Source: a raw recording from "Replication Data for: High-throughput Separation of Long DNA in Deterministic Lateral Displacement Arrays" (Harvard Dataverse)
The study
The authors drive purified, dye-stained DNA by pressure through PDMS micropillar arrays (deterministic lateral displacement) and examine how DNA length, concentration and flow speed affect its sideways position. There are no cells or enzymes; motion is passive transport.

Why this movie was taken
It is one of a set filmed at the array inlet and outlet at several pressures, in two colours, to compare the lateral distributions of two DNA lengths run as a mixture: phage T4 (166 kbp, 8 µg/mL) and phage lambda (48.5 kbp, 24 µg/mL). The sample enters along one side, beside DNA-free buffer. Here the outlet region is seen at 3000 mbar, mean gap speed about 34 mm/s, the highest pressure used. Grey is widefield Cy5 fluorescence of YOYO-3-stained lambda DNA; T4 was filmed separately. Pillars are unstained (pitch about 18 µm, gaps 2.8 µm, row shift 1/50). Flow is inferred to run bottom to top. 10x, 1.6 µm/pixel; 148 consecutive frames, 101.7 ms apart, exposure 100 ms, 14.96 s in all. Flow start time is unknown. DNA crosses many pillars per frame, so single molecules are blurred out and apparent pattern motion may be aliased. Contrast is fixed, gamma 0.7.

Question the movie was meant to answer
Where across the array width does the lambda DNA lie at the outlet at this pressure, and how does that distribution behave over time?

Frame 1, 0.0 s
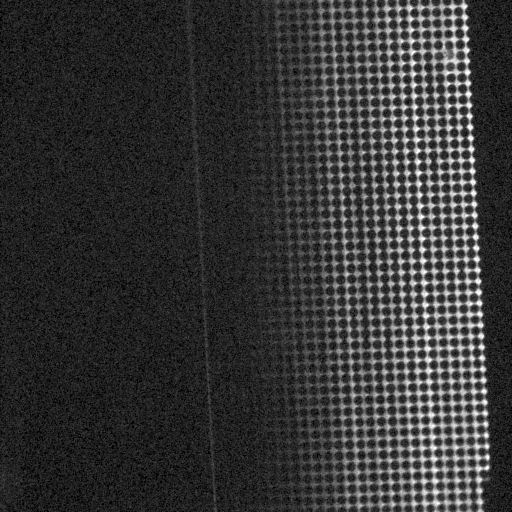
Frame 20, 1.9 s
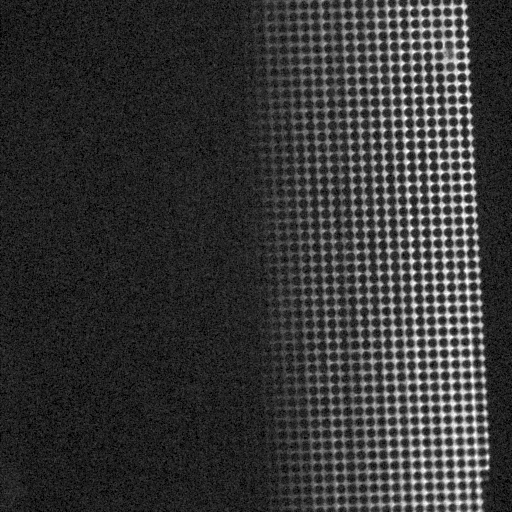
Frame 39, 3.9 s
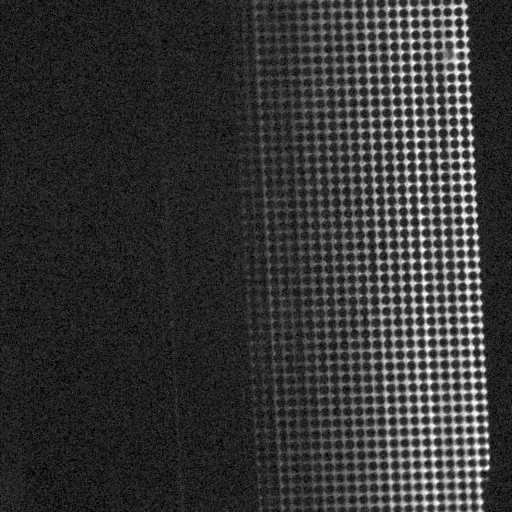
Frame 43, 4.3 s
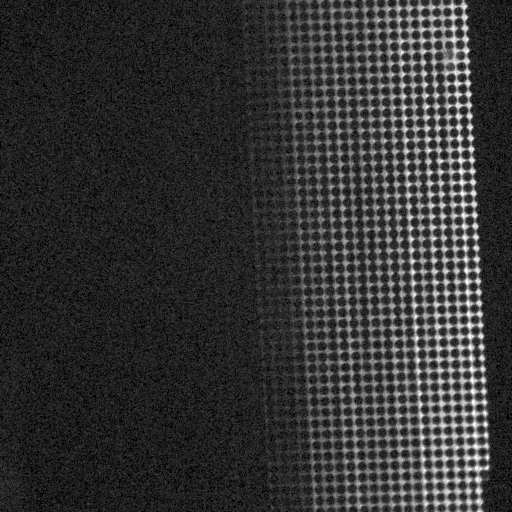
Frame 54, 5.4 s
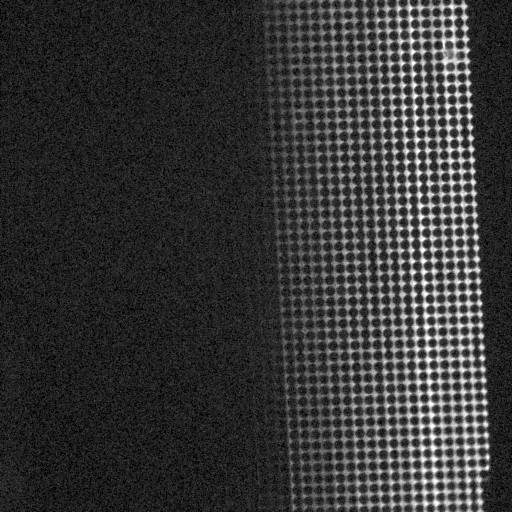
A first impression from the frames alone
Rare far-displaced DNA lanes repeatedly use one exit column, which may point to one upstream source. Seen: thin lanes run well outside the band, mostly for one exposure, seven times in column 25 (0.0, 2.7, 3.1, 7.9, 9.8, 10.4, 13.0 s). Each stays in one pillar column through the field. Established: a fully bumped particle keeps its pillar column, so its exit column reports its entry column. Inference: particles entering anywhere across the sample stream should leave over a range of columns. Repeated use of one column therefore suggests a single release point, such as entangled DNA caught on one upstream pillar or inlet corner and shedding pieces, or entry only at the outer edge of the sample. Because the signal is smeared along the whole field yet still visible, one source would need far more dye than one lambda molecule. T4 crosstalk or stained contaminants remain possible.

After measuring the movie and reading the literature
Rare bright DNA-dye clumps exit near one lane
In this 15-second recording, rare bright objects carrying far more dye than one DNA molecule crossed the array well beyond the main DNA stream, and 7 of the 9 brightest used the same lane; that lane lies near where an object pushed sideways all the way from the inlet side wall should exit, but neither that origin nor a snagged source was tested.

What was not tested comes first. No inlet movie could be opened, so where these objects start is inference. All the movies appear to show one device, and the column preference is significant only in this recording.

The lanes themselves are real. All seven listed column-25 events are present, and a weaker one was missed. Background pseudo-lanes gave no false events. All seven stay in one column through the field.

Each lane is the motion blur of a short object. At 3000 mbar 2 of 13 events are split across two exposures; at 1000 mbar 7 of 8 are. A short body at the listed gap speeds predicts about 24% and 93%. Four of eight fitted breaks have two sharp ends; three have one broad end, and the only 3000 mbar break is moderately wide, so some bodies may be extended.

They are far brighter than one lambda molecule. With the paper's throughput, the eight column-25 events correspond to about 480-5,500 molecules each, assuming equal residence time and dye load. T4 bleed-through looks too weak. Whether they are DNA clumps, stained dirt or dye aggregates cannot be told; the DNA and dye solutions were not filtered.

The column-25 preference depends on the cut. It holds 7 of the 9 brightest far events, but 10 of 22 of all events. Against equal use, p is 0.001 and 0.03; against a distribution that merely falls away from the band, 0.035 and 0.15. Lambda at 1000 mbar also has column 25 first, not significantly; T4 at 3000 mbar falls steadily.

Why column 25? The reader is right that a fully bumped particle keeps its column. The array's length and pitch imply a full displacement of 25.9 columns, so a body starting in the wall lane should exit near 25-26. That would explain the position without a snag. Two measurements speak against it: column 26 is almost empty in this movie, and T4 at 100 mbar peaks at column 22, short of full displacement. I give the wall-lane account about 50%, chance or a falling distribution 30%, and a single snag 10%.

The source paper does not report these lanes; its Video S1 probably shows them, and it proposes entangled groups that displace more. Sorting of clusters by size is known. What remains new is small: a count and brightness estimate of rare far objects, and a one-recording column excess. Imaging the inlet wall lane and filtering the stained sample would decide.

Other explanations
(a) Chance, or a distribution that simply falls away from the band: about 30%. For: p = 0.15 over all events against that null; 0 of 4 other movies significant; T4 3000 falls steadily; post-hoc column. Against: 7 versus 1 strong events in columns 25 and 24 (p = 0.035), pooled with lambda 1000 10 versus 1 (p = 0.006).
(b) One upstream snag shedding pieces (the reader's idea): about 10%. For: one-column excess; stuck DNA is visible in this device. Against: waiting times show no regularity or bursts (CV 0.91, random range 0.57-1.37; only 10 events, so weak). Not excluded; a deposit at the inlet wall would look the same.
(c) Partly bumped bodies steered by debris or pillar defects: about 7%. Lanes are already in column 25 at the upstream edge and do not hop in view; upstream defects are untested.
(d) T4 bleed-through: under 3%. Static T4-channel spots at 23-54 grey show 1.3-2.2 in Cy5 (4-6%) at 3000 mbar, 6-9% at 1000 mbar. Two other spots do not isolate bleed-through: one lies near the band (12-17%), one is brighter in red than in blue. A red lane of 42 would need several hundred grey in the T4 channel, where the largest far lane at 3000 mbar is 19; scales differ between movies, so indicative. T4 carrying transferred YOYO-3 is not excluded.
(e) Camera or display artefact: under 1%.

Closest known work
PMC9611613 (source, opened) is nearest: same data, and the idea that entangled groups displace more. Left as new: discrete far events, their brightness in molecule equivalents, and the column-25 excess in one recording.
PMC13118485 (opened, passages): microspheres and clusters routed by size in DLD; no DNA, no single exit column.
PMC11506467 (opened, passages): flow and critical size near DLD side walls deviate; no exit-lane pattern.
PMC10893274 (opened, word search only, no match) and PMC10603618 (abstract only): collective DNA waves in pillar arrays, a whole-stream effect.
Four searches showed no paper on rare DNA clumps leaving in one column; that is a limited search.

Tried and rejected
Noise (0 pseudo-lane events). T4 bleed-through. Hopping at debris in view. Periodic shedding (weak). Link to band pulses: column 21 p = 0.60, 22 p = 0.11, 20 p = 0.96, total p = 0.95.
PROJECTION, AVERAGING, EXCERPT: each lane is a 100 ms time exposure, so it is motion blur of a short object, not a filament. Averaging each straightened column over the field can hide partial lanes but cannot create a column preference; the lanes are also visible in single raw frames. The 15 s excerpt with 10 column-25 events can exaggerate a preference, which is the main weakness. Smoothing 0.5 px and gamma do not move lanes; skipping the gamma decode changes brightness ratios by about 12-39%. Detection needs roughly hundreds of lambda equivalents, so single molecules in the far region would be unseen.

